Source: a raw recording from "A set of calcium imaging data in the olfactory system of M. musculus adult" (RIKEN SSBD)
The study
Two-photon GCaMP imaging of the adult mouse olfactory system, from sensory neurons to mitral/tufted cells, comparing activity during nasal airflow and during odors at several dilutions.

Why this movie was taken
It is one trial of a concentration series with butyric acid and 'Hex' (hexanoic acid or hexanal); here Hex 1:2700, odor and dilution inferred from the file label. A living, tracheotomized mouse is artificially sniffed, one cycle per 0.6 s (inferred). GCaMP3 is in mitral/tufted cells, probably their dendrites in glomeruli (inferred). Both panels show the same 497 x 24 µm strip (0.66 µm per pixel). Top, gray: fluorescence, fixed contrast. Bottom: dF/F against the mean of 48-53 s, blurred by 4 µm: black no change, red +30%, yellow +80%, white +150% or more, blue -25%, cyan -50%. There are 208 frames, 0.106 s apart, each the mean of 3 scans, covering 48.0-69.8 s of a 73 s recording. Stimulus times are not recorded; odor onset near 55 s is only inferred, from other sampled trials. No motion or bleaching correction, and detector offset is not subtracted.

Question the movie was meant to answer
Does mitral/tufted calcium change during the trial with this odor dilution, where along the strip, when and in which direction?

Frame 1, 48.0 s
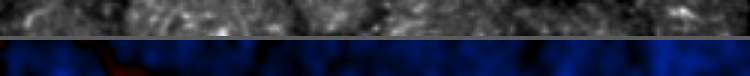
Mitral and tufted cells, the olfactory bulb's output neurons, probably fill this strip with their apical dendritic tufts. The GCaMP3 fluorescence gathers into textured patches roughly 50-110 µm wide, separated by dimmer gaps, the size expected of neighbouring glomeruli. From other work, each glomerulus collects axons from sensory neurons expressing one odorant receptor. Their glutamate depolarizes the tufts, directly and through external tufted cells, and calcium enters through voltage-gated channels and NMDA receptors. Periglomerular and short-axon cells inhibit the tufts, so an odor can raise calcium in one glomerulus and lower it in another. Many sensory neurons also respond to airflow pressure, so the 0.6 s artificial sniffs may drive a rhythm without odor. The trial asks how diluted Hex changes this airflow-driven state, glomerulus by glomerulus.

At this moment, presumably before odor, the tufts sit modestly below their own 48-53 s average along nearly the whole strip, most clearly around the bright tuft near one end. Only a small patch beside a dim gap is slightly above it. Such a shared dip fits a trough between sniff-driven calcium rises, but one frame cannot separate that from slow drift or tissue movement. No glomerulus stands out as strongly active, and resting brightness alone reflects sensor and dendrite density as much as calcium.

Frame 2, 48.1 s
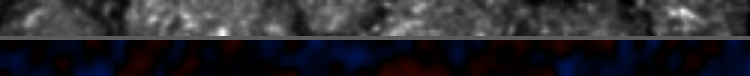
The tufts are climbing together out of the trough and pass their average level within one 0.106 s frame. The far-end tuft climbs furthest, from about 10% below average to 1% below, while the third patch lags, still about 3% low. The average is taken over several sniffs, so crossing it marks mid-cycle rather than rest. The small mixed areas slightly above and below it fill no glomerulus and are probably noise, so none stands out as active or inhibited.

A shared climb fits sensory neurons excited by one inhalation, whose glutamate would depolarize many tufts nearly together, with small differences in delay between glomeruli. Indicator speed does not rule this out: in beating heart cells GCaMP3 rises in about 0.06 s (PMC4630588). Slow drift would not reverse this fast. The bright dendrites keep their lateral positions to about 0.1 µm, but a brief change in depth could also dim and brighten everything. A dip that recurs every 0.6 s would favour the sniff, and glomerulus-specific changes in the rhythm would favour neurons over movement.

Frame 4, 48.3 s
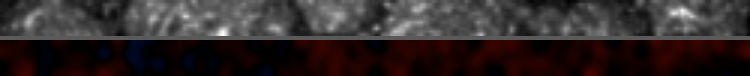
The tufts continue from their average level to slightly above it along most of the strip. The rise peaks about 0.1 s after the previous frame, at roughly 4-6%, and is already easing now. Most patches share it, and the dim gap beside the first patch follows only weakly.

The climb has lasted about 0.2 s, a pace that suits GCaMP3, so a sniff-driven calcium rise is plausible. Airflow would excite pressure-sensitive sensory neurons, whose glutamate would depolarize many tufts nearly together. The easing is staggered: the large second patch is already back at its average, the fourth, fifth and far-end tufts are falling, and the first and third patches are only now at their highest. Different airflow drive, inhibition or calcium clearance among glomeruli could produce such an order, although at this amplitude noise could too. No single glomerulus stands out, and one rise cannot establish a 0.6 s rhythm.

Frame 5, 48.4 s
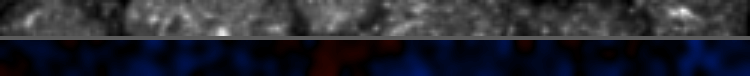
The tufts along most of the strip sink together from slightly above their average to about 2-4% below it within one 0.106 s frame. The third patch is the exception: it is still about 2% above, next to a fourth patch that has dipped.

This speed is compatible with calcium. The average is the middle of the sniff cycle, so crossing it does not require the tufts to fall below rest, and a drop of about 7% in the fourth and far-end tufts is within reach of an indicator that in heart cells fades over about 0.2 s (PMC4630588). As the inhalation passes, sensory drive would lapse and periglomerular inhibition would add to the fall. A small movement in depth could dim most tufts too, but it would not easily leave one glomerulus behind. In butyric acid trials from this mouse, the far-end glomerulus almost loses this rhythm once odor suppresses it while its neighbours keep cycling, which favours neural activity over movement. The third tuft probably receives later drive or clears calcium more slowly.

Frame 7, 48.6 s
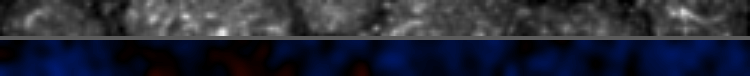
Most tufts pass through the bottom of their shared dip and start to recover. The low deepens along the strip about 0.1 s after the previous frame, most in the fourth patch and the far-end tuft, at about 8-10% below average. It has now eased in both. The second patch recovers furthest, back to its average, while the third has lost its earlier rise and the first is only now at its lowest, about 5% down.

This bottom falls about 0.53 s after the 48.0 s low, roughly one sniff cycle given the 0.106 s sampling, so airflow coupling gains support. The order matches the preceding rise: the second patch leads, and the first and third trail. Glomeruli with different receptors probably receive the airflow drive at slightly different times, or their tufts clear calcium at different rates. Differences of a few percent could still be noise, and two lows cannot establish a rhythm. No glomerulus shows a sustained response.

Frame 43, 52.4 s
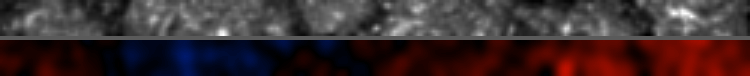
The tufts are cycling with the artificial sniff about every 0.60 s, presumably before odor. The low near 52.1 s falls close to six periods after the one near 48.5 s, so the rhythm is now well supported.

Within it, the fifth and far-end glomeruli have strengthened over the last two sniffs. The fifth patch, which had peaked at only about 1-4%, now reaches about 13%, and the far-end tuft has gone from about 5-9% to 14%. The large second patch meanwhile runs slightly low. Other trials from this mouse lack the fifth patch's sustained rise at this time, so it is probably a spontaneous change in excitability or inhibition, and shows that sniff responses can shift by 5-10% without odor.

Glomeruli also keep their order: the second patch leads, and the first peaks about 0.1 s after the far-end tuft and stays raised while others fall. Receptor-specific airflow drive, local inhibition or calcium clearance could set these delays. The steady lateral position of the dendrites, and amplitudes that change in some glomeruli but not others, make tissue movement an unlikely main cause.

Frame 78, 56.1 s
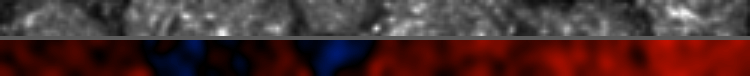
The strip divides at about 55.3-55.4 s: the far-end glomerulus is strongly driven while the sniff rise of its neighbours fails. Until 55 s most tufts had kept peaking at 4-11% each sniff. On this sniff the far-end tuft jumps to about 23%, twice its previous peak, while the second and third patches stay below average and the fourth and fifth barely reach it. By 56.0 s the far-end tuft is at 28%, and its trough has risen to baseline. The fourth and fifth now recover to about 11-15%, the first is up about 6%, but the third is flat at about 5% low, with its sniff rise gone.

This is probably odor onset. The other two Hex trials from this mouse split in the same way within about 0.1 s, so drift or a chance focus shift is unlikely. The far-end tuft probably receives extra glutamate from Hex-sensitive sensory neurons. Periglomerular and short-axon inhibition would explain the failed rises elsewhere; a change in airflow as odor valves switch is possible, since butyric acid trials also show an early dip in the second, fourth and fifth patches.

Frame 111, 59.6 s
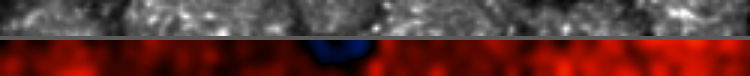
Odor drive has spread from the far-end glomerulus to most of the strip, with a different delay in each. The fourth and fifth patches strengthen abruptly at 56.6 s, to peaks of about 22-29%, and their troughs rise to about 6-10% above baseline. The far-end tuft holds its peaks near 25-29% and falls almost to baseline between sniffs. The first patch climbs gradually, reaching about 14% by 59.6 s, and the second joins only after about 58 s, peaking near 16%. The third does not join: it cycles weakly around baseline, at about half its usual amplitude.

The far-end tuft keeps its place in the cycle, but the second, fourth and fifth now peak roughly 0.05-0.1 s later than before odor. The same delay appears in the other two Hex trials and is not shared by the far-end tuft, so it is not a timing error. Slower or more weakly sensitive sensory input, added to earlier airflow input, could cause it, as could feedforward inhibition. The third tuft's damped sniff response suggests inhibition or little Hex input. Its dendrites lose contrast, but without lateral movement, as expected if calcium falls within them.

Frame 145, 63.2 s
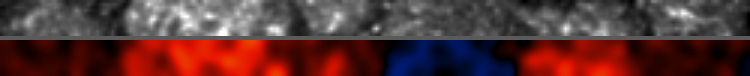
The response reorganizes between about 61.2 and 62.5 s, probably because odor is ending. The fifth patch steps up first, from peaks near 23% to 42% at 61.4 s, with the first patch reaching about 22%. The far-end tuft makes its last raised peak at 61.4 s, then cycles around a lower level with troughs about 13% below baseline. The second patch peaks at 40% at 62.1 s and stays 17-26% up. The third, quiet until now, rises to about 18%. The fourth loses its excitation and sinks to about 10% below by 63.0 s.

In butyric acid trials from this mouse, a strongly driven glomerulus switches off at about 61-62 s, and the other Hex trials repeat the changes seen here, which supports odor offset. Stopping the odor would withdraw sensory drive from the far-end and fourth tufts and release others from inhibition, giving off responses; juxtaglomerular cells in mouse bulb are known to respond to odor offset (PMC3578271). Opposite changes follow glomerular borders while dendrites stay in place, so movement is unlikely. The blurring of the fourth tuft's dendrites probably reflects lower calcium in them.

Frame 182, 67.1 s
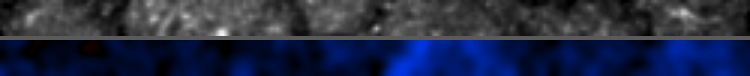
The after-discharge fades glomerulus by glomerulus, while the fourth stays suppressed. The fifth patch returns to baseline by about 64.5 s; the second keeps peaking at 13-16% until about 65 s, then drops back; the third, after peaks up to 19%, declines over the same seconds. All now cycle within a few percent of baseline. The far-end tuft swings with every sniff from about 11-14% below to 0-7% above, still centred low.

The fourth patch cycles between about 15% and 8% below baseline. Its sniff rhythm persists at half its earlier size, so airflow input still reaches tufts held at a lower calcium level. Lateral inhibition from excited neighbours should have eased as they calmed, so slow inhibition, post-odor suppression or sensory adaptation fits better. The fourth is low in the other two Hex trials too, whereas in butyric acid trials it is suppressed during odor and raised afterwards. Its low therefore depends on the odor, which argues against bleaching or a chance focus change.

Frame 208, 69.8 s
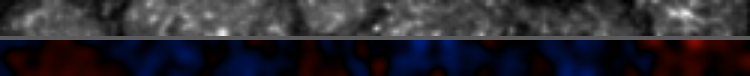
The tufts are largely back in their airflow-driven state, and the fourth glomerulus is slowly recovering. It still falls about 12% below baseline at the shared low near 69.5-69.6 s, but climbs to about 4% below by 69.8 s. Its sniff rhythm remains about half its pre-odor size, so sensory input reaches it and a slowly fading suppression is likely. The far-end tuft's mean level has also recovered most of the way, with swings of about 13% below to 5-10% above. A brief rise of about 10% in the third patch near 68 s soon fades.

The far-end tuft falls fastest after the 69.2 s high, while the first comes down later. The first patch has trailed it by about 0.06-0.1 s throughout, so the lag probably comes from airflow drive or calcium clearance rather than odor.

Across the trial, the far-end, fourth and fifth glomeruli are excited during the odor, followed by the first; the far-end and fourth are suppressed afterwards. The second rises late and, like the third, peaks around or after the end of odor. Repetition in other Hex trials supports an odor response, although stimulus times are not recorded.

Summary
Mitral and tufted cells probably fill this strip with their apical dendrites, in about six glomerulus-like patches. Sensory neurons excite them with glutamate, and periglomerular and short-axon cells can inhibit them, so GCaMP3 fluorescence can move either way. From 48 to 55 s all patches cycle about every 0.60 s by roughly 3-10%, with fixed delays between glomeruli, as expected of airflow-driven sensory input. At about 55.3 s the far-end patch doubles its sniff peak to 23%, while the sniff rise of the second to fifth patches fails. The fourth and fifth strengthen at 56.0-56.6 s to peaks of about 22-29%; the first climbs gradually and the second follows after about 58 s. The third stays near baseline with a damped rhythm. Between 61.2 and 62.5 s the state switches: the fifth rises to 42%, the second to 40%, the third to 18%, while the far-end and fourth patches drop below baseline. The excited patches settle by about 65-66 s; the fourth stays 8-15% low and is partly recovered at 69.8 s.

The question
Yes, with one reservation. Tuft calcium changes in every patch, differently along the strip. The far-end, fourth and fifth patches rise from about 55.3-56.6 s, the first more slowly; the second and third are briefly held down, then rise mainly late. After about 61.5 s the far-end and fourth patches are suppressed. The same sequence at the same times appears with Hex 1:900 and 1:8100, with no clear ordering by dilution, whereas butyric acid gives a different pattern with similar switch times, about 55.1 and 61-62 s. That supports an odor response lasting about 6 s. Tissue movement is an unlikely cause: dendrites hold their lateral position to about 0.1 µm, and in butyric acid trials the suppressed far-end patch almost loses its sniff rhythm while neighbours keep theirs. Unrecorded stimulus times and the lack of a blank trial leave valve or airflow transients as a possible contribution, especially to the first dip.

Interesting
First, the fifth patch rises twice, at odor onset and again at about 61.3 s, as the second and third also rise. The second step probably marks the end of odor, as release from inhibition or an off response like those of juxtaglomerular cells (PMC3578271). It is weaker in the other Hex trials, and the fifth patch had already strengthened before odor here. Confidence in the step is high, in its cause low. Varying odor duration would test it.

Second, the fourth patch is excited during Hex and suppressed afterwards, but suppressed during butyric acid and raised afterwards. Confidence in the reversal is high, in its mechanism low. Recording sensory terminals too, or blocking GABA-A or GABA-B receptors, would help separate inhibition from changed input.

Third, during Hex the second, fourth and fifth patches peak about 0.05-0.1 s later within the sniff, while the far-end patch keeps its timing. This appears in all three Hex trials, so timing within the sniff may carry odor information beside amplitude. Confidence is moderate, because sampling is 0.1 s and GCaMP3 is slow. Faster imaging aligned to recorded airflow would test it.

